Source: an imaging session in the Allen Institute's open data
# Same pictures, different cells: visual cortex in a mouse that worked both running and still

For 35 minutes, a well-trained mouse did one visual task in two ways. She sat still for several minutes, then ran for several, then sat again, and she caught the same share of picture changes in both states. Her visual cortex, however, represented the same eight pictures with substantially different cells. Some excitatory cells almost stopped answering their preferred picture when she ran, others answered almost only then, and the exchange reversed each time she settled.

The two halves of this exchange appear to have different causes. The cells that dropped out mostly followed the eye, which took up a new position during running. The cells that came in gained a little from that position but responded fully only when she ran. A wide pupil, the usual sign of arousal, reproduced neither effect. Throughout, a changed picture evoked about twice the activity of a repeated one.

## The circuit and the experiment

Primary visual cortex (V1) receives the retinal image through the thalamus and passes it to surrounding areas, among them the lateromedial (LM), anterolateral (AL) and anteromedial (AM) areas. Excitatory cells in the upper layers carry much of this traffic. Each responds to particular features in a limited part of the retinal image, and its response also depends on local inhibition and on what the animal is doing.

This Allen Institute session followed 626 excitatory cells at once with the calcium indicator GCaMP6f: 192 in V1, 211 in LM, 208 in AL and 15 in AM. They lay 175 and 275 µm deep (only 275 µm in AM), in layer 2/3 and towards layer 4. "Activity" below means the calcium events that accompany firing, sampled about 11 times a second. Isolated spikes are often missed.

The mouse, a 201-day-old female, was head-fixed on a wheel. A natural picture flashed for a quarter of a second every 0.75 s, and she earned water by licking when it changed. Premature licks postponed the change. About 4% of flashes were left out. She had seen these pictures in 27 earlier sessions. Grey-screen periods flanked the hour-long task, and a short film followed.

As is usual with familiar pictures, responses were sparse. About 2% of cells produced an event on a given repeated flash. Over the hour, 329 cells (53%) distinguished among the pictures, most favouring one or two. Many of the others were simply not suited by these pictures: 138 of the remaining 297 responded reliably to the film.

All measurements below come from this one session. Other work is cited by name, and mechanisms are interpretations.

## 1. Two bodily states gave the same hit rate

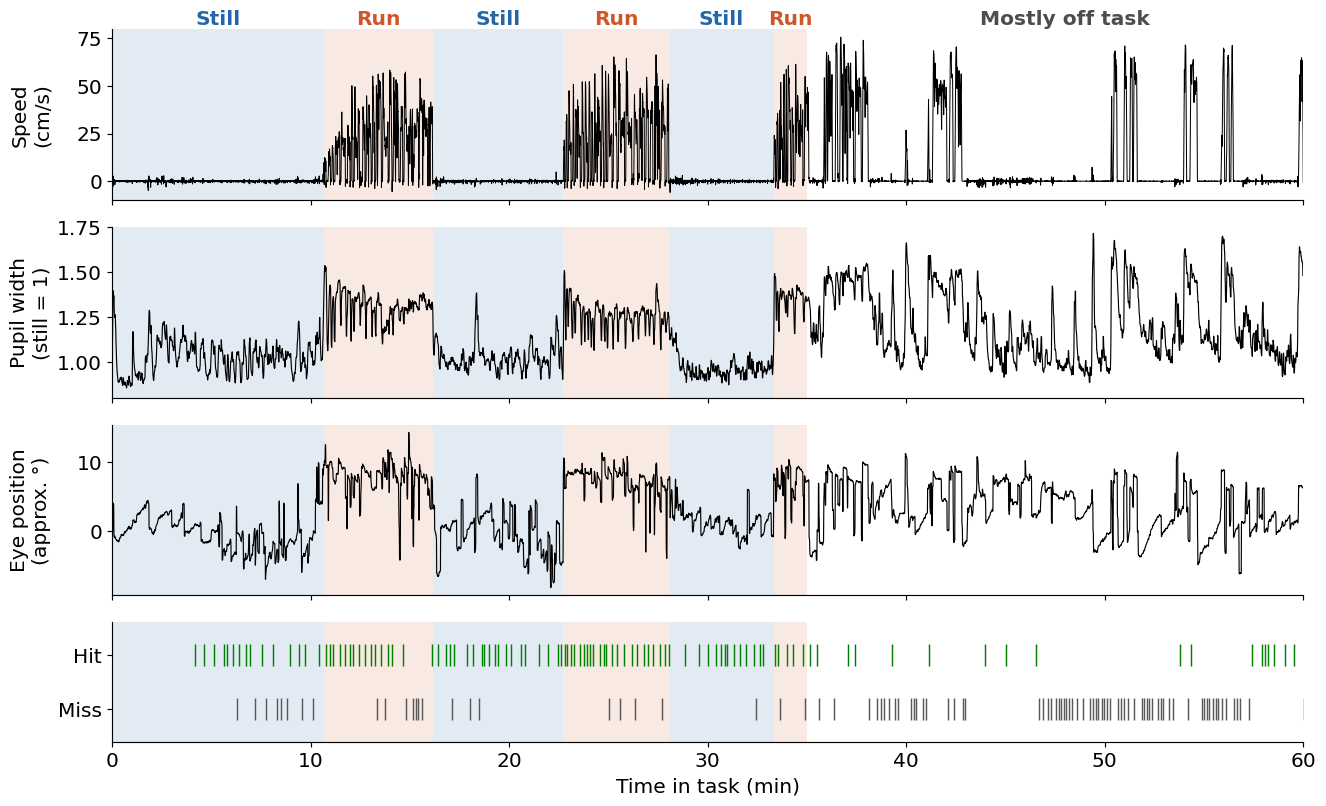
The figure shows speed, pupil, eye position and outcomes through the hour. The first five blocks lasted between 5 and 11 minutes each. In running blocks the mouse moved at about 30 cm/s, pausing to drink. Her pupil was 31% wider than in still blocks. Her eye also moved sideways by roughly 8° (an uncalibrated estimate) and stayed near that position for minutes.

She caught 47 of 59 changes while still (80%) and 44 of 57 while running (77%). When still she licked sooner, at a median 0.41 s against 0.49 s, and more freely, on 17% of eligible repeats against 6%. Running therefore paid better: 3.5 rewards a minute against 2.4, after the warm-up. It may restrain impulsive licks, because she stopped the wheel before she answered.

After 35 minutes she largely gave up, scoring on only 18 of 87 changes, though she still touched the spout in long bouts. In this late period, running, pupil size and eye position partly came apart, which helps to separate their effects on the cells.

## 2. Running exchanged the cells that represent a picture

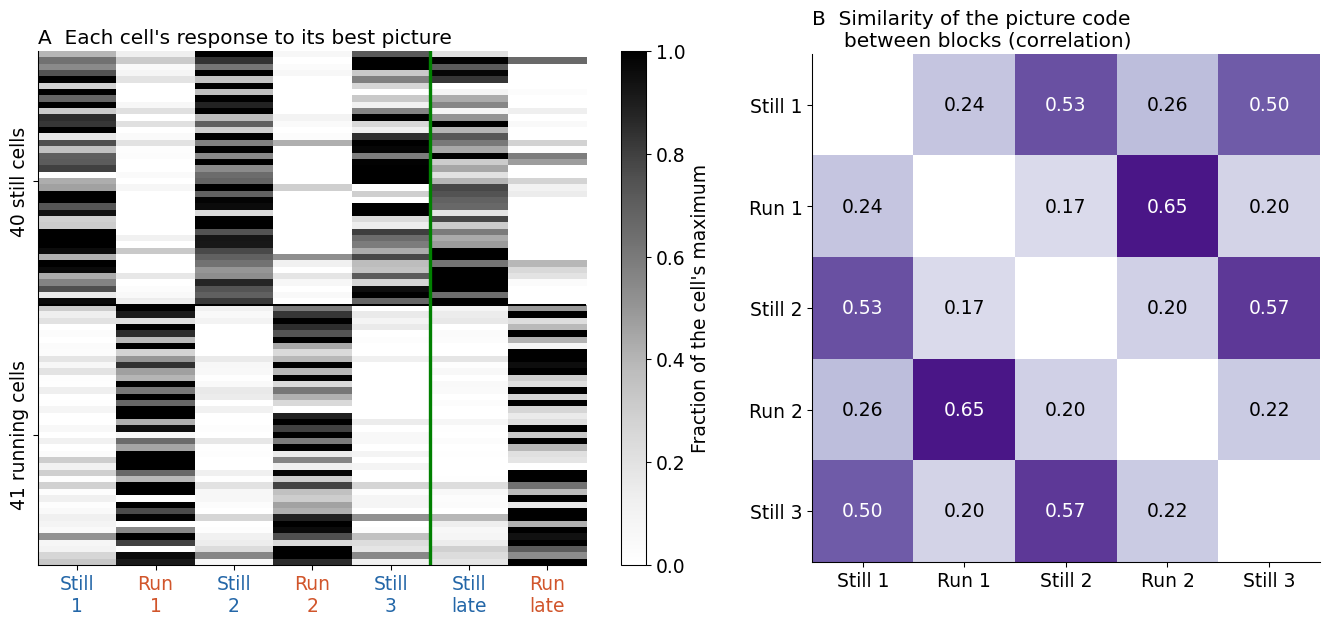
On average, running did the expected thing: activity on repeated flashes rose 1.5-fold. That average hides two opposite groups. Of 213 cells that were picture-selective in the first 35 minutes, 41 responded significantly more to their best picture during running and 40 significantly less. Chance would give about 11 in total. Call them running cells and still cells. Both kinds occurred in V1, LM and AL, at both depths, and for all eight pictures.

Panel A shows them trading places block by block. The two columns right of the green line come from the late period, which played no part in choosing the cells. There, 40 of 41 running cells and 35 of 40 still cells kept their preference. Depending on how the groups are drawn, running cells responded six to ten times more during running than at rest, and still cells four to seven times less. Raw fluorescence, which includes some signal from surrounding tissue, showed the same directions, but the still cells were fewer and their contrast only about twofold.

The whole population pattern changed too (panel B). With all selective cells weighted equally, the pattern that distinguishes the pictures correlated at 0.56 between blocks of the same state and at 0.22 between states. Slow drift cannot explain this. Two still blocks separated by 17 minutes resembled each other (0.50) far more than any block resembled the next one (0.17 to 0.24). V1 changed most, from 0.62 within a state to 0.17 across states. LM went from 0.48 to 0.17, and AL, the most tolerant, from 0.59 to 0.30.

Turning up every cell by the same factor would leave these correlations largely intact. Something must be selecting among the cells.

## 3. One group followed the eye, and the other needed running

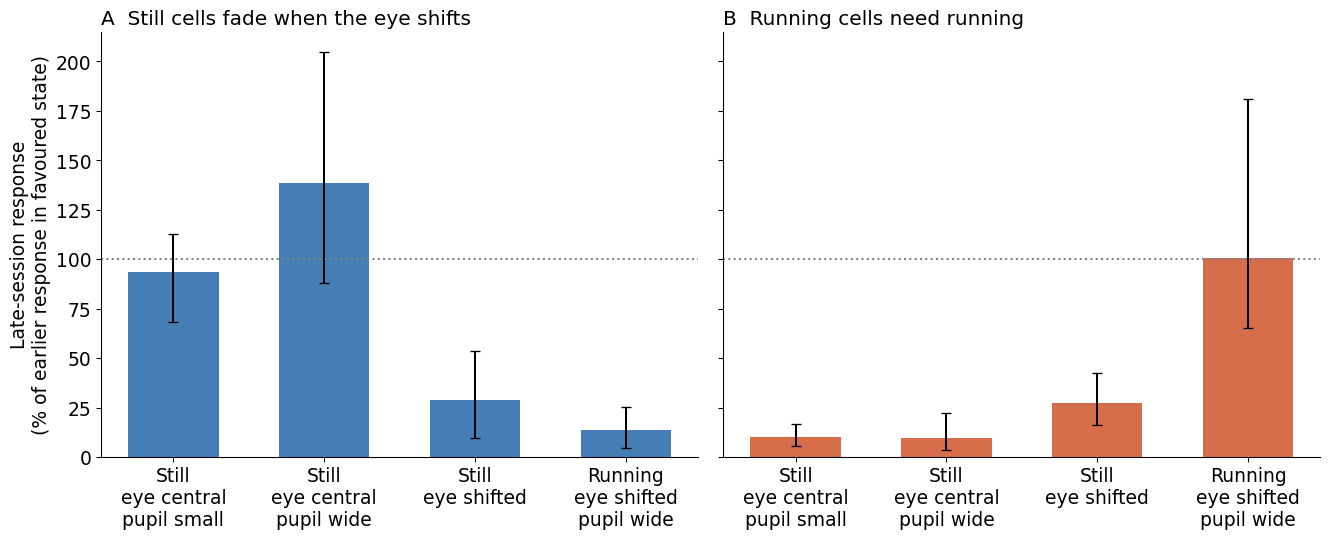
Late in the session the mouse sometimes sat still with a pupil as wide as in the earlier running blocks. At other times she sat still with her eye near the running position. The bars show each group's response in these conditions, as a percentage of its earlier response in its favoured state, with 95% intervals.

Still cells gave 93% with the eye central and the pupil small. A wide pupil did not suppress them (138%). With the eye shifted and no running they fell to 29%, and 32 of the 36 cells that could be tested declined, in V1, LM and AL alike. The further the eye turned, the less they responded. During running they gave 13%, not reliably lower than with the eye shift alone.

Running cells behaved differently. They gave 10% at rest, whether the pupil was small or wide. A shifted eye raised them modestly, to 27%. Running restored them to 100%, although the mouse was no longer doing the task.

The likely mechanism for the still cells is optical. When the eye turns, a different part of the picture falls on each receptive field, and a narrowly tuned cell loses the feature that drove it. AL's greater tolerance would fit the larger receptive fields of higher areas, though none were mapped here. The running cells probably need extra drive to cross threshold. Locomotion is known to raise visual responses of V1 excitatory cells and to alter the activity of several classes of interneuron (Pakan et al., 2016, eLife). Because this mouse almost never ran with her eye central, running cells may need the new view and the extra drive together.

The brain also shifted slightly with running, and its movement in depth was not measured, but this is an unlikely explanation. Resting brightness in the two groups changed by less than 2%. Eye position still predicted the loss of response after allowing for sideways displacement of the tissue, and the other selective cells did not fade when the eye shifted.

The eye may not be the whole story, since still cells fell less far, to 50%, when moments of spout contact were left out. In the film, little more than half of them were quieter during running, so direct suppression by locomotion remains uncertain.

## 4. The running code was clearer, and a few cells sufficed to read it

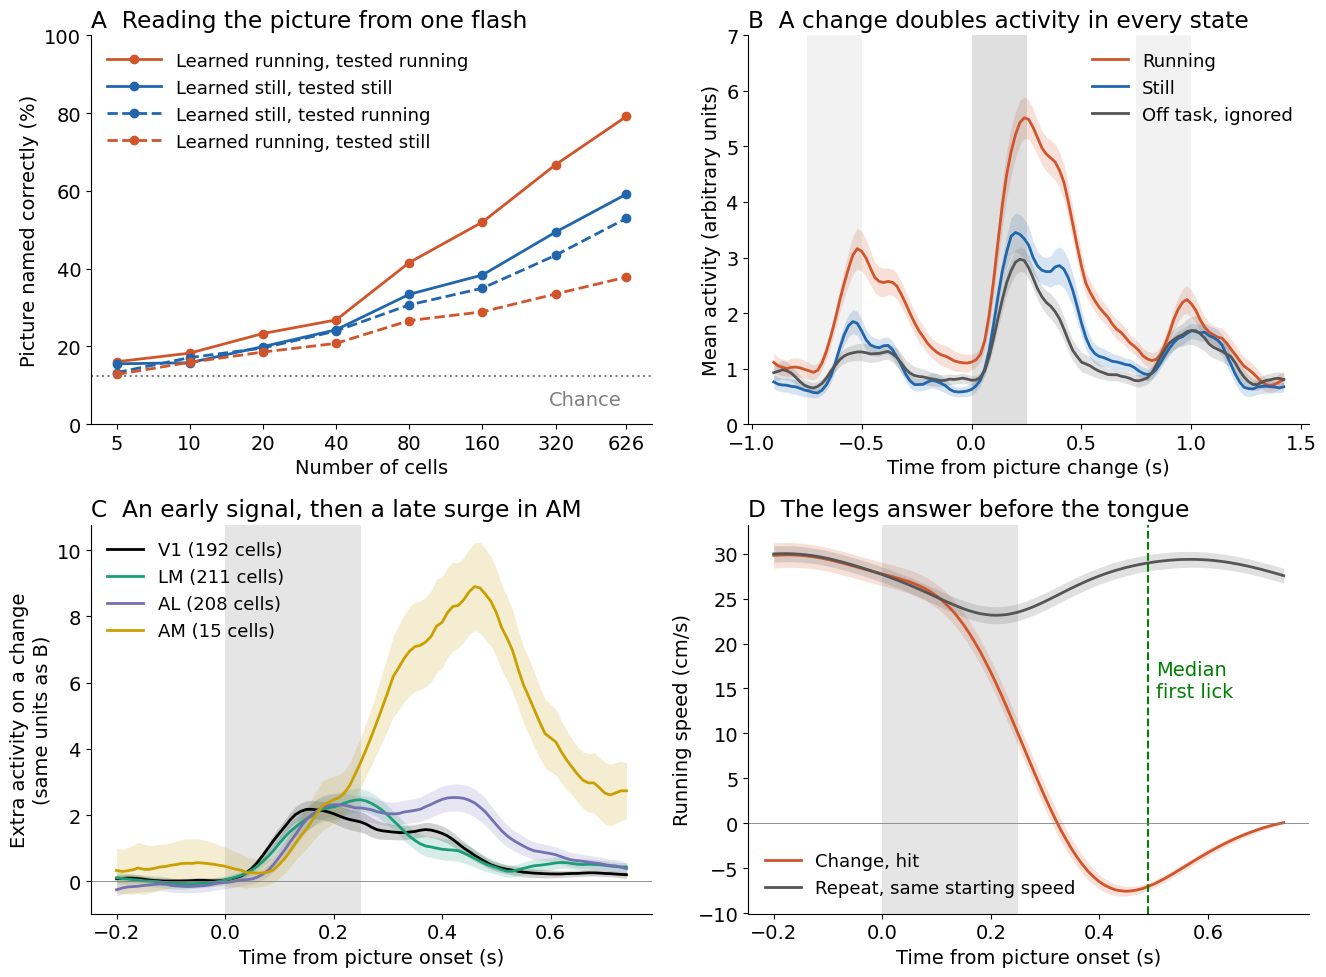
Panel A shows how well a simple weighted sum of cells names the picture from one repeated flash that it has not been trained on. Chance is 12.5%. With equal training, all 626 cells gave 79% during running and 59% during stillness. Random sets of 160 cells gave 52% and 38%, and sets of 40 gave only 27% and 24%. Better readout during running is known across mouse visual areas (Christensen and Pillow, 2022, Nature Communications). Here it came with fewer false licks but no gain in hit rate.

Random cells do poorly because most are silent on most flashes. The 32 best cells from the first running block scored 71% in later running blocks, close to the 74% of nearly the whole population in that test. The remaining cells together still reached 60%. A downstream neuron would need only a few dozen inputs, if they were the right ones.

Which inputs are right depends on state. A readout learned during running fell to 38% during stillness, while one learned during stillness kept 53% during running. These scores also followed the eye. In the resting mouse late in the session, a shifted eye lowered the still readout from 74% to 50% and raised the running readout from 34% to 54%.

The two codes do not conflict, however. One readout trained on the pooled flashes of both states reached 83% during running and 67% during stillness. On the first flash of a changed picture it approached 90% in both, which may explain the equal hit rates. The cells also revealed her state: one flash told running from stillness with 74% accuracy from 160 cells and 87% from all.

## 5. A change doubled activity, whichever cells were responding

A changed picture evoked 1.9 times the activity of the same picture repeated when the mouse was still, and 2.1 times when she ran (panel B). It evoked 1.8 times as much on some 60 late changes that she ignored without running or licking. The doubling therefore needs neither a lick nor a reward. Using the first 0.3 s, the population ranked a change above a repeat in 88% of comparisons, and 80 random cells did so in 70%. The same signal did not reliably separate hits from her 25 misses while she was working (59%, where 50% is chance).

Adaptation is the probable source. Inputs used by the repeated picture weaken, and a new picture arrives through fresh ones. Depressing synapses can reproduce both cortical responses and mouse errors in this task (Hu et al., 2021, PLoS Computational Biology). Such a mechanism works with any set of cells, so it would survive the exchange.

Yet the mouse cannot simply lick whenever these areas become more active. A repeat during running evoked about as much activity as an ignored change at rest. A repeat that followed a rapid eye movement in the resting mouse evoked 2.8 times the usual activity. Activity also rose after eye movements on a grey screen, so that burst may not be visual. While working, she licked on only 6 of 30 repeats that followed an eye movement, far below her hit rate. One guess is that downstream circuits discount activity that accompanies her own movements.

One picture was hard for her when she ran. She ran straight through 6 of 9 changes to it, against 3 of 48 changes to the other seven, although she caught it all three times in the still blocks. The recorded cells identified that picture on all nine occasions, and their total response to it was the second largest of the eight. These few trials suggest that information can be present in visual cortex and go unused.

## 6. Cortex signalled a change just before the legs braked

The extra activity on a change reached half its peak at about 0.08 s in V1, 0.12 s in LM and 0.14 s in AL (panel C), differences of less than one imaging frame. The 15 AM cells had caught up by 0.2 s. They then surged to more than three times the level of the other areas, peaking near 0.45 s.

The wheel shows how little time the decision took (panel D). The running mouse slowed by about 6 cm/s around ordinary repeats, beginning before the picture appeared, as though preparing to stop. On hits her speed departed from this pattern at about 0.17 s. It had halved by 0.23 s and reached zero at 0.32 s, well before the lick at 0.49 s. On 4 of her 13 running misses she stopped and then licked just too late, so she had probably seen the change.

V1, LM and AL signal early enough to contribute to braking. AM may too, since the mesh of axons and dendrites around its cells signalled changes from about 0.1 s. The surge comes too late. On running hits, activity in the AM cells was 1.4 times its repeat level in the first 0.2 s and nine times that level between 0.3 and 0.6 s. In the resting mouse, this late activity was about twice as large on hits as on ignored changes. It may reflect the action or its consequences more than the detection. Two cells supplied over half of AM's extra activity, so it need not typify the area.

## 7. Cells that preferred the same picture fluctuated together across areas

Most pairs of cells varied almost independently from flash to flash. With the average response to each picture removed, correlations during stillness averaged 0.007 within an area and 0.006 between areas. The strongest shared pattern accounted for only 1 to 2% of the variance.

In calcium events, though not in raw fluorescence, shared preference mattered more than shared location. Cells in different areas that preferred the same picture correlated at 0.017, against 0.007 for cells in the same area with different preferences. For reliably responding cells viewing their preferred picture, the correlation reached 0.13 within areas and 0.11 between them. During running, both values were about 0.05 or less, though largely different cells were then responding.

The most striking group comprised five widely spaced V1 cells and one AL cell, all preferring the same picture. The V1 cells correlated at about 0.35 with one another and 0.2 to 0.3 with the AL cell, even after allowing for eye position and pupil size. Four of the six were still cells. On a grey screen they were nearly silent and uncorrelated. They look like recipients of a common, fluctuating visual input more than an assembly that ignites by itself, although connections were not measured.

## 8. Missing flashes excited a few cells and misled the resting mouse

Ten of 626 cells clearly increased their activity when a flash was left out: three in V1, four in LM and three in AL. Each responded on 6 to 29% of omissions, and about 20 others responded more weakly. Nine of the ten were at least as active on a prolonged grey screen as during the task, which suggests that pictures normally hold them down. Such cells ramped up in ordinary grey gaps too, until the next picture cut them off. During an omission the ramp continued, to roughly three times their grey-screen level. Rebound from inhibition could explain this without any prediction. So could disinhibition by VIP interneurons, which ramp up during omissions of familiar pictures (Garrett et al., 2020, eLife).

The resting mouse licked during only 1 of 28 omissions, but on 24 of 33 flashes that followed one (73%), nearly her hit rate for real changes. Recovery from adaptation predicts this error (Hu et al., 2021). The recorded cells support that account only partly. Their response to the returning picture rose by 36% in fluorescence and by roughly 10 to 20% in events, far short of the doubling on a real change. While running she licked on none of six such flashes, in keeping with her greater restraint in that state.

## What this session suggests

In this mouse, a familiar picture had no single fixed set of cells in upper visual cortex. Which cells responded depended on where the eye pointed and on whether she was running. Without the eye record, the still cells would have looked like cells inhibited by locomotion. The contrast between a new picture and a repeated one was much more stable than the cells that carried it. That may be what allowed her to switch states repeatedly without losing accuracy, though only an experiment that controls gaze and running separately could establish it.

